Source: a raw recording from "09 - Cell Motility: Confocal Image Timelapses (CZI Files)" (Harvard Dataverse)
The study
Live cells carrying a constitutive red reporter were imaged in hydrogels (3D culture inferred) under three conditions: Control, Stiff and CondMed (inferred: untreated, gel stiffening, conditioned medium). Each had three gels and three fields per gel, in four sessions. Species, cell type and gel composition are not stated.

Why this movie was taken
It is one of many recordings collected for cell tracking and motility; this is Stiff, gel 1, field 1. Left (grey): red reporter, maximum projection of 27 confocal planes (nominal step 5.67 µm). Right: the same signal in red over brightfield (middle plane only), which the authors used to track gel drift. Nine frames, 1 h apart, over 8 h, labelled hours 37-45 (file clocks suggest about 2 h later); what hour 0 marks and treatment timing are unknown. Field 639 µm, 1.07 µm/pixel. Contrast is fixed within the movie; the brightest parts saturate. Drift in xy and focus is uncorrected: motion shared by the field is gel or stage drift, and cells can brighten or fade by entering or leaving the imaged depth. Brightfield also shows objects outside that depth. Large round outlines are unidentified.

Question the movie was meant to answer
Do individual cells move or change shape in this gel over these hours, once shared drift is set aside?

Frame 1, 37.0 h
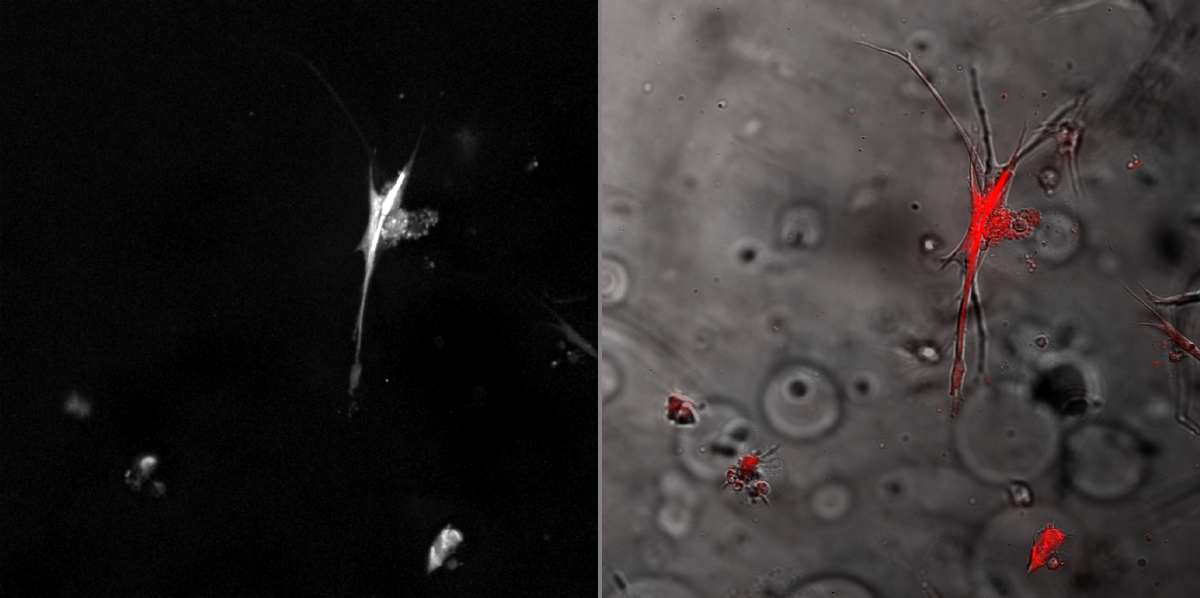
The cells here sit in a water-rich gel and fill themselves with a constitutive red reporter, so the signal marks cell body and processes, not a particular activity. In other 3D matrices, spindle-shaped cells push out actin-based protrusions, grip the matrix through integrins, pull with actomyosin, and often must degrade or deform the mesh before the cell body can follow. Stiffening could give them firmer grip but also tighter confinement; one field cannot separate these, and the movie asks only whether cells move or reshape.

At 37 h, one cell is strongly polarised. Its bright body tapers into a trailing or leading process (direction unknown) with a small swelling and a finer tip beyond it, while thinner processes fork from the opposite end, one very long, giving a span of roughly 400 µm. Such extension suggests it has already found adhesion and a path through the gel. Straight, double-edged strands with little reporter run alongside; they could be dim processes, unlabelled cells, or vacated channels. The grainy, reporter-positive cluster against its flank resembles a blebbing or fragmenting cell, though shed material is possible; one compact cell farther off is similarly beaded. Other cells are compact, one with short spikes, and a second extended cell with forked processes reaches in at the field edge, so spreading varies greatly within this gel.

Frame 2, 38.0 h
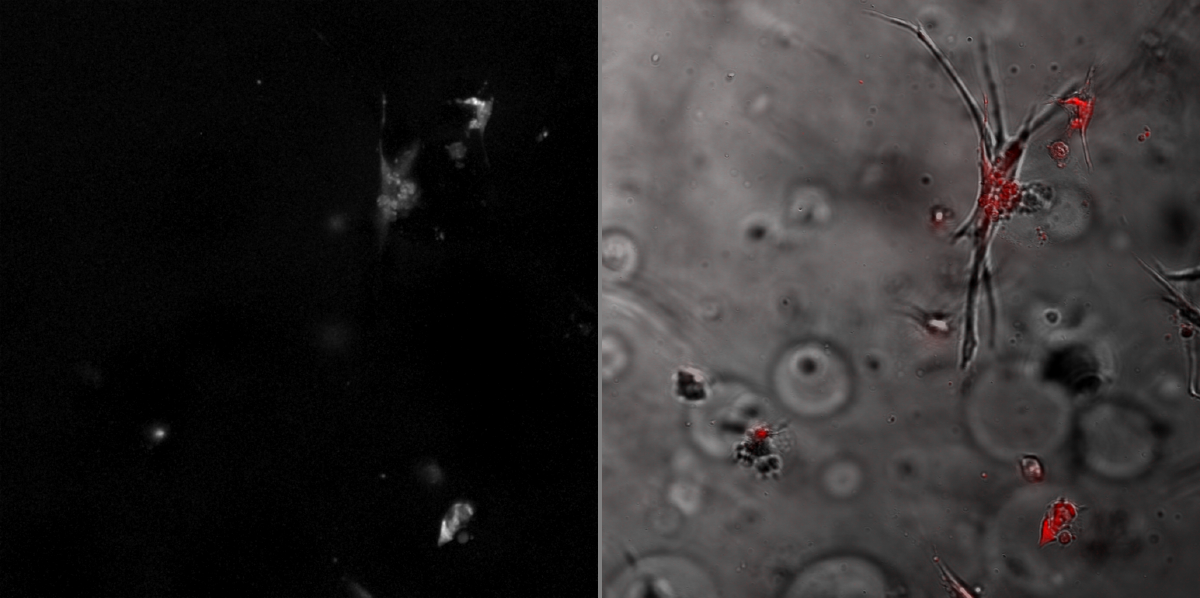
The imaged depth has probably shifted, so this hour gives little evidence of migration. The polarised cell's smooth body and long process lose most of their reporter, yet their brightfield outlines persist and look slightly defocused. Other cells change both ways: the compact cells on the far side fade, while the angular, spiked cell near the forked end brightens, though its outline was already there at 37 h. A pure change in expression would not easily do that. The landmarks and cells also share a displacement of roughly 30 µm, consistent with gel or stage drift.

Cell lysis could also empty cytosolic reporter within an hour, and granular signal now covers part of the place where the smooth body lay, as if that body were breaking up. The cluster was already granular at 37 h, however, and could extend across the body at another depth, hidden until then by the much brighter body in the projection; its outer part goes dark in the same hour. New blebbing is therefore not shown, nor excluded. Departure is less likely, since no equally bright cell appears nearby. The long processes remain visible without reporter, so the dim strands noted earlier need not be unlabelled cells.

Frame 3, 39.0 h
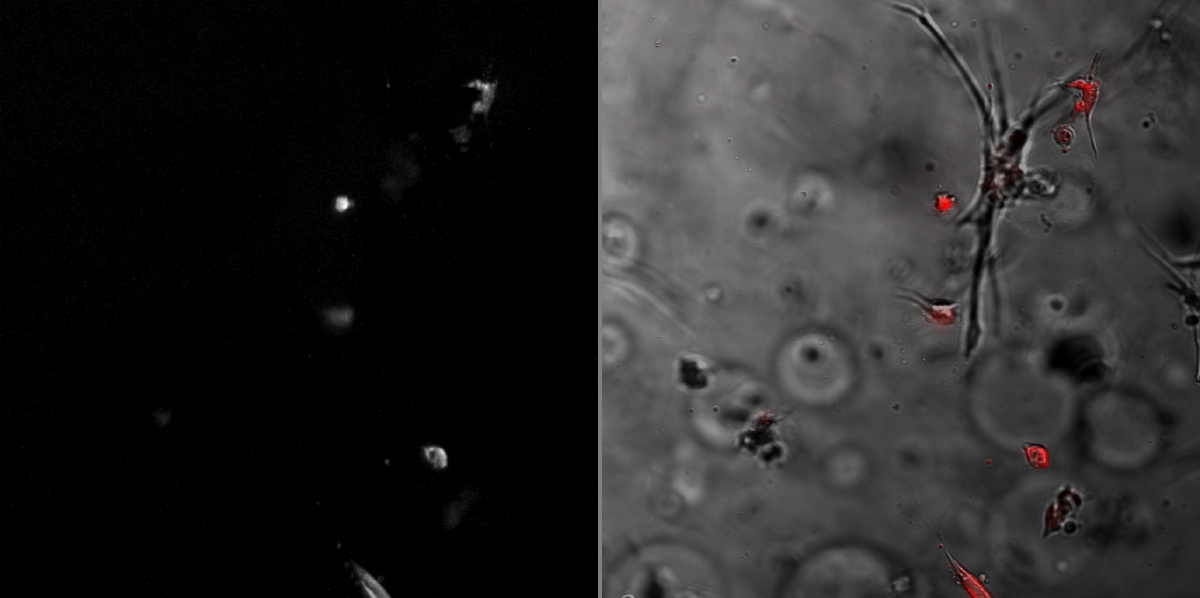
The cells largely hold their places in the gel over this hour: once a shared shift of roughly 15 µm is set aside, neither the large polarised cell nor its compact neighbours clearly migrate. The swelling on its long process stays about 190 µm from the flank cluster, though the fine tip beyond the swelling is no longer visible, and the forked processes still diverge as before, so there is no clear extension or retraction. Such persistence would suit processes stably anchored or confined by the matrix, though it cannot show that stiffening is responsible.

The reporter again changes in opposite directions. The beaded cluster and the larger, spiked compact cell fade, while its small compact neighbour, the rounded cell by the polarised cell's flank, the tailed cell below it and the distant spindle brighten, mostly within outlines already present. The rounded and tailed cells also sharpen in brightfield as the polarised cell blurs. This supports a continuing shift in imaged depth and weakens lysis as the main cause, though death within the granular cluster remains possible. Its changed texture could likewise be defocus.

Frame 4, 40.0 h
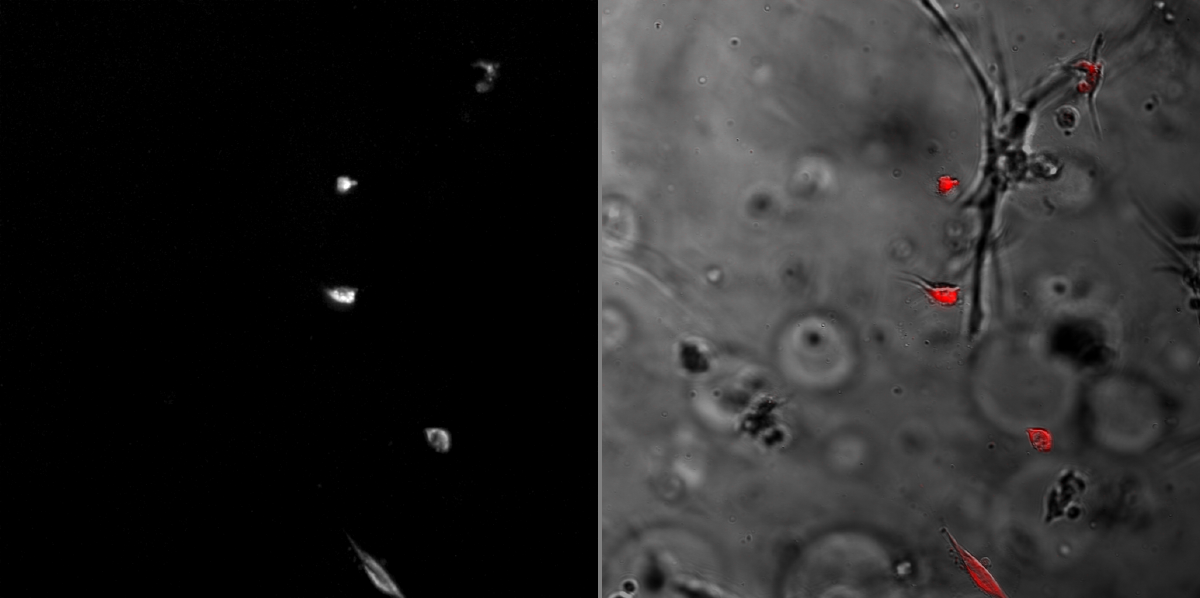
The cells still hold their positions in the gel: after a shared displacement of about 19 µm is removed, the rounded, tailed and compact cells show no clear migration, and the polarised cell's long process keeps its length. A mesh that supports these processes but resists passage of the cell body could explain this, though cells that are simply resting would look the same.

The one candidate shape change is in the rounded cell beside the polarised cell, where reporter now fills a small nub facing its neighbour. That could be a bleb or short protrusion, but the refracting outline already reached that side at 39 h, so a depth change could reveal it equally well.

The depth shift explains the rest: reporter strengthens in the tailed cell and is lost from the flank cluster, while the spiked cell keeps its outline but only patchy signal. The cluster's granules persist in brightfield without reporter, so this fading cannot time a death.

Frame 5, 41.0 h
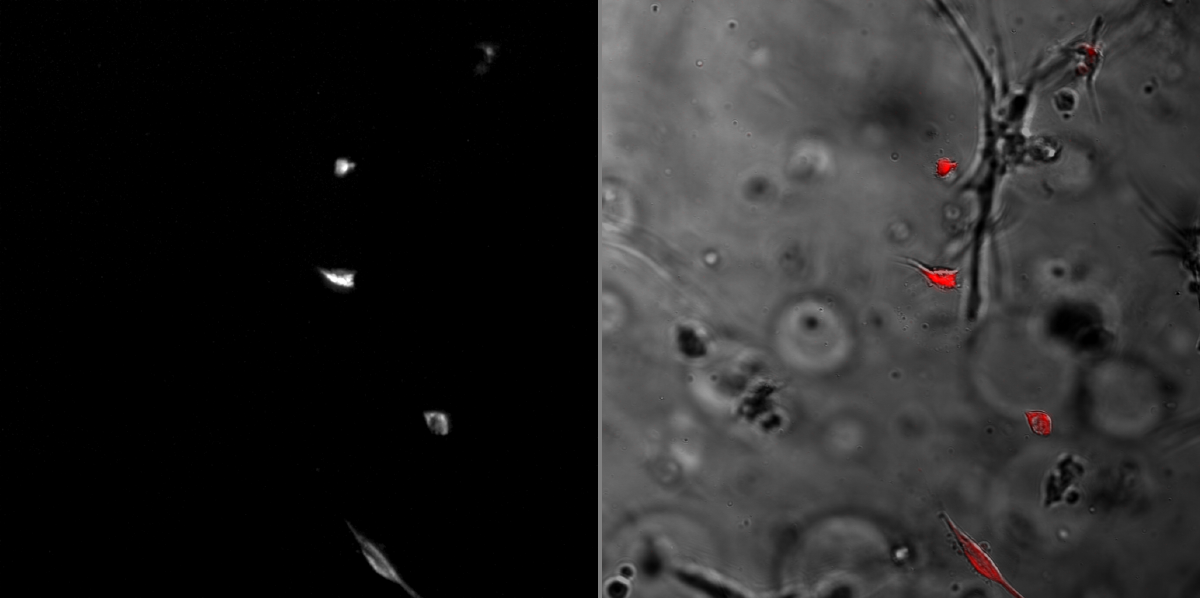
The cells still stay put in the gel: after a shared displacement of about 17 µm is removed, the rounded, tailed and small compact cells shift only a few micrometres, too little to call migration. The polarised cell's long process also ends where it did relative to its body.

The tailed cell carries more reporter into the base of its tail, but the tail was already outlined at 40 h and keeps its length. Continued depth drift therefore explains this better than a new protrusion, and the spiked cell near the forked end, which loses reporter while its outline persists, fits the same drift.

The rounded cell keeps its nub toward the polarised cell. Blebs in other cells usually retract within minutes, so this looks more like a stable protrusion or a fixed body contour, though hourly frames could catch separate blebs. The small compact cell appears slightly more angular, perhaps from subtle cortical remodelling, but a different set of optical sections could produce that.

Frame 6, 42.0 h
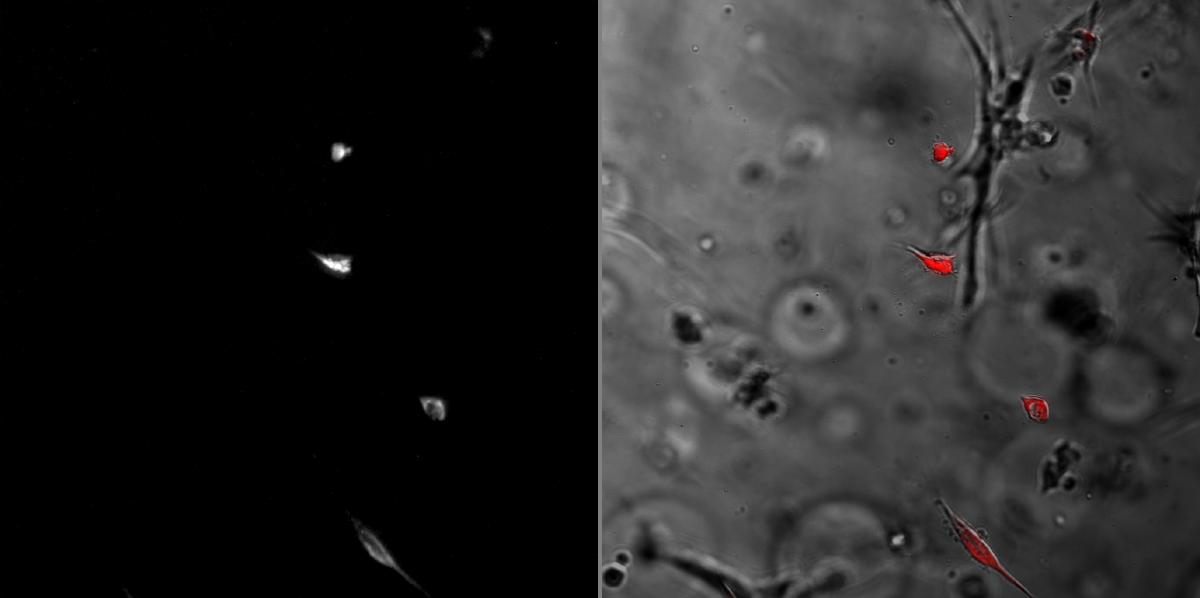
The cells remain anchored in the gel: with a shared displacement of about 16 µm set aside, the rounded, tailed and small compact cells keep their positions, and the polarised cell's long process ends in the same place relative to its body.

The small compact cell keeps the angular outline noted at 41 h. Its corner reaches at most about 1 µm farther from the cell's centre, within the error of these images, so no protrusion is shown to be growing there; a cortex that holds its shape is the simpler reading.

The distant spindle loses reporter along its upper taper, while the outlined tip and the body's internal pattern keep the same spacing to within about 1 µm. This shifts the apparent centre of the signal away from the tip without showing that cytoplasm has slid; a change in imaged depth or overall brightness would do the same. The rounded cell's nub persists another hour, further weakening a single transient bleb.

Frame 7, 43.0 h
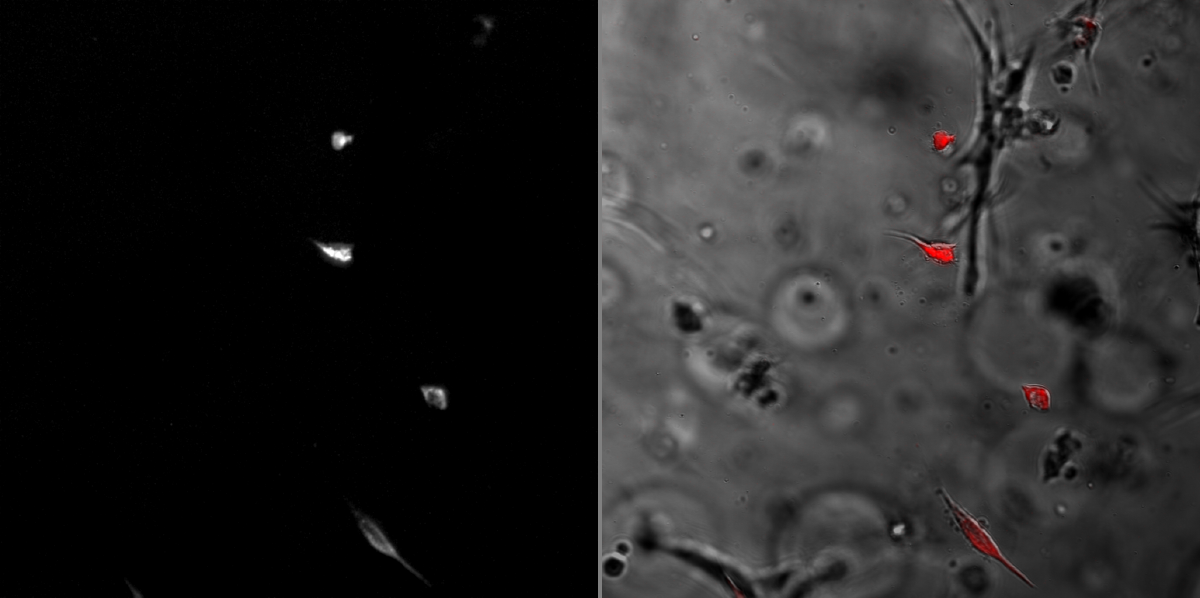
The cells stay anchored for another hour: with a shared displacement of about 12 µm removed, the rounded, tailed and small compact cells move by no more than a few micrometres, and the polarised cell's long process keeps its end point.

The tailed cell now shows a longer continuous, curved tail in brightfield. Most of that length was already faintly traceable at 42 h, however, and reporter still stops near the tail's base. The tail therefore probably came into better focus, leaving at most a few micrometres of possible growth. Such a tail could be a gripping protrusion or an unretracted rear, but without body movement its role cannot be assigned.

The spindle's body again keeps its distance from its upper tip, and reporter still stops short along the taper, so there is no sign of the body moving within its outline. The small compact cell stays angular and the rounded cell keeps its nub, consistent with slow or absent cortical remodelling. The reporter-bearing process at the lower edge is mostly carried into view by drift.

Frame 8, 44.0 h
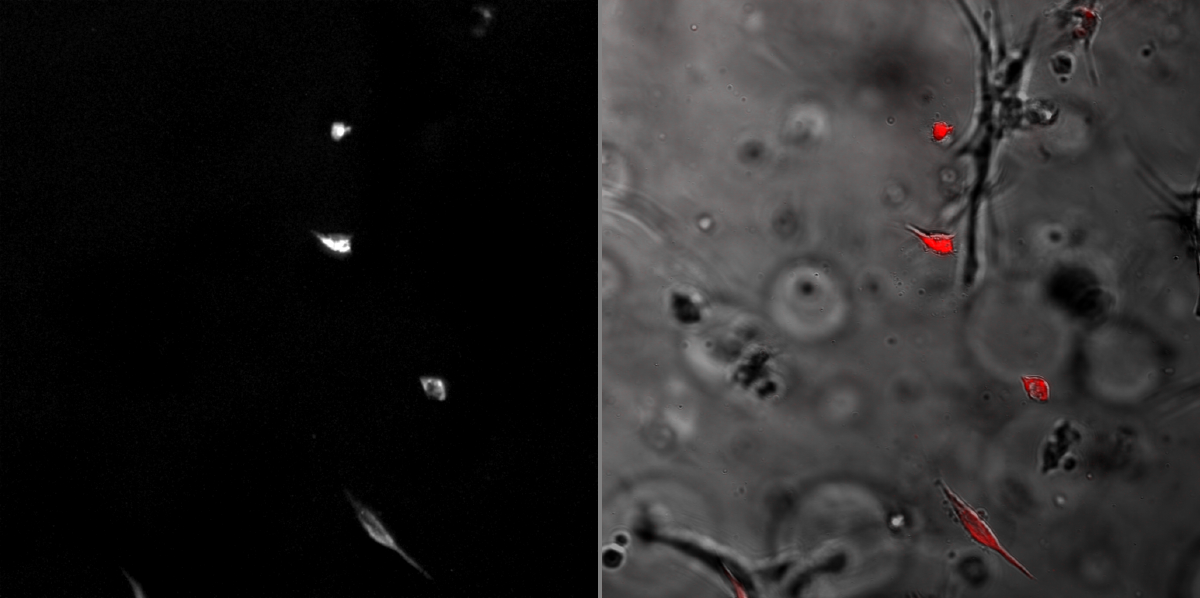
The cells remain anchored: with a shared displacement of roughly 10 µm removed, the rounded, tailed and small compact cells stay within a few micrometres of their places, and the polarised cell's long process keeps its end point.

The main candidate event is in the tailed cell, whose sharply visible tail is about 20-25 µm shorter. Retraction is possible, with actomyosin pulling in a tail that lost its grip. However, the remaining part follows its old course, a faint trace seems to continue beyond it, and the reporter reaches about as far from the body as before. The outer tail, sharply visible only at 43 h, has therefore probably left focus again. The body is brighter, but the rounded, compact and spindle cells brighten together, each by roughly 10-30%, so this is not evidence of cytoplasm drawn back from the tail.

The spindle's upper taper also regains reporter up to near its outlined tip, which suits restored visibility in a process that never emptied. The rounded cell's nub and the small compact cell's corner persist without extending, so neither has yet developed into a longer protrusion.

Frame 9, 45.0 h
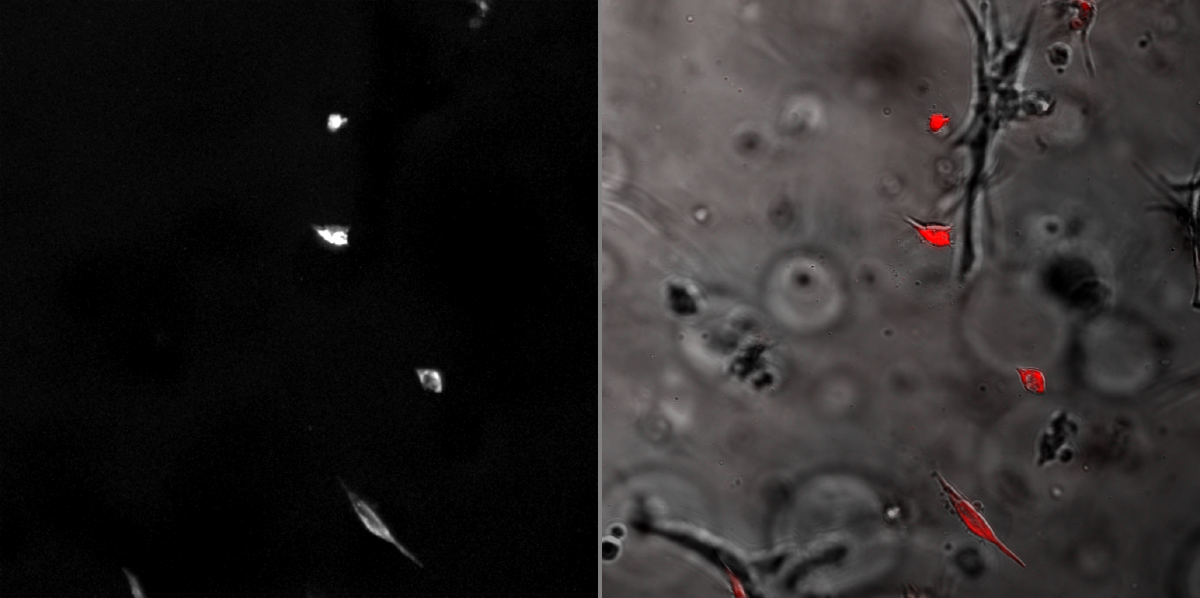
The cells end the recording still anchored: with a shared displacement of roughly 10 µm removed, the rounded, tailed, compact and spindle cells stay within a few micrometres of their places, and the polarised cell's long process keeps its end point.

The tailed cell's sharply visible tail shortens a little further, by about 5 µm, and its reporter reaches about 5 µm less far along it. A slow retraction is therefore still possible, but a faint trace continues along the old course and the body does not advance, so loss of focus remains the better reading. The small compact cell's corner and the rounded cell's nub persist without measurable growth. Signal rises in every traced cell and in the background at once, which points to a change in imaging and not to more reporter in particular cells.

Over eight hours, no cell clearly migrates. Any remodelling is small and local, perhaps because cells are confined, firmly adherent or simply quiescent; this field cannot say whether stiffening is the cause.

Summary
In 3D gels generally, a cell moves by protruding, gripping the mesh, pulling with actomyosin and making room for its body. Here the cells span very different degrees of extension, from compact bodies to one polarised cell spanning roughly 400 µm at 37 h, but none completes that cycle visibly. Between 37 and 39 h the polarised cell loses its reporter while its body and processes persist in brightfield, and other cells sharpen and brighten inside existing outlines. A shift in imaged depth explains this better than changed expression or lysis. From 39 to 45 h the rounded, tailed, small compact and spindle cells keep their arrangement while the gel carries them together; total shared drift exceeds 100 µm. Local changes are modest: a nub on the rounded cell, faint at 39 h and persistent from 40 h, an angular corner on the small compact cell that barely changes after 41 h, and a tail that looks longer at 43 h and shorter at 44-45 h. The common rise in signal after 43 h also occurs in another field of this gel and in two control fields, so it is not a response of these cells. Firm adhesion, confinement or quiescence could each explain the stability.

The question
Mostly answered for movement. Relative to the shared drift, no trackable cell clearly migrates: from 39 to 45 h cell bodies hold position to within about 6 µm. Movement can be detected at this sampling, since one cell in a control field travels about 110 µm between 37 and 41 h; most other traced control cells also stay put. The jump from 37 to 39 h is poorer evidence, because depth changed as well.

Shape change remains unresolved. No change exceeds what focus could produce: the compact cell's corner grows by about 1 µm at most after 41 h, and the tail's apparent lengthening and shortening leaves a faint trace along the same course. The polarised cell's process appears roughly 25 µm shorter at 39 h than at 37 h because its fine tip is no longer visible, while its swelling keeps its place. Few cells and hourly sampling prevent attributing stability to stiffening.

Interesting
1. The rounded cell's narrow nub is present in every frame from 40 to 45 h, much longer than an ordinary bleb lasts. In plastic 3D gels, invadopodia-like protrusions lasting hours can open a channel before a cell moves (PMC6175826); whether this nub is one is a guess, low confidence. Actin and cortactin reporters imaged every few minutes would test it.

2. Dim strands run beside the polarised cell's processes at 37 h, with another cell near its fork. Cells may share tracks or follow matrix already opened by a neighbour. The alignment is clear, its cause unknown. Membrane dye with labelled gel would separate processes from channels, and protease inhibition would test whether cells cut them.

3. The granular cluster on the polarised cell's flank carries reporter at 37 h, covers part of the body's place at 38 h, and keeps its outline after the signal fades. It could be a dying neighbour, shed material or part of the polarised cell itself. A similar granular mass lies against a spread cell in a control field, so stiffening is not needed for it. Annexin V, a membrane-impermeant dye and a caspase reporter, imaged with deeper stacks, could distinguish these.

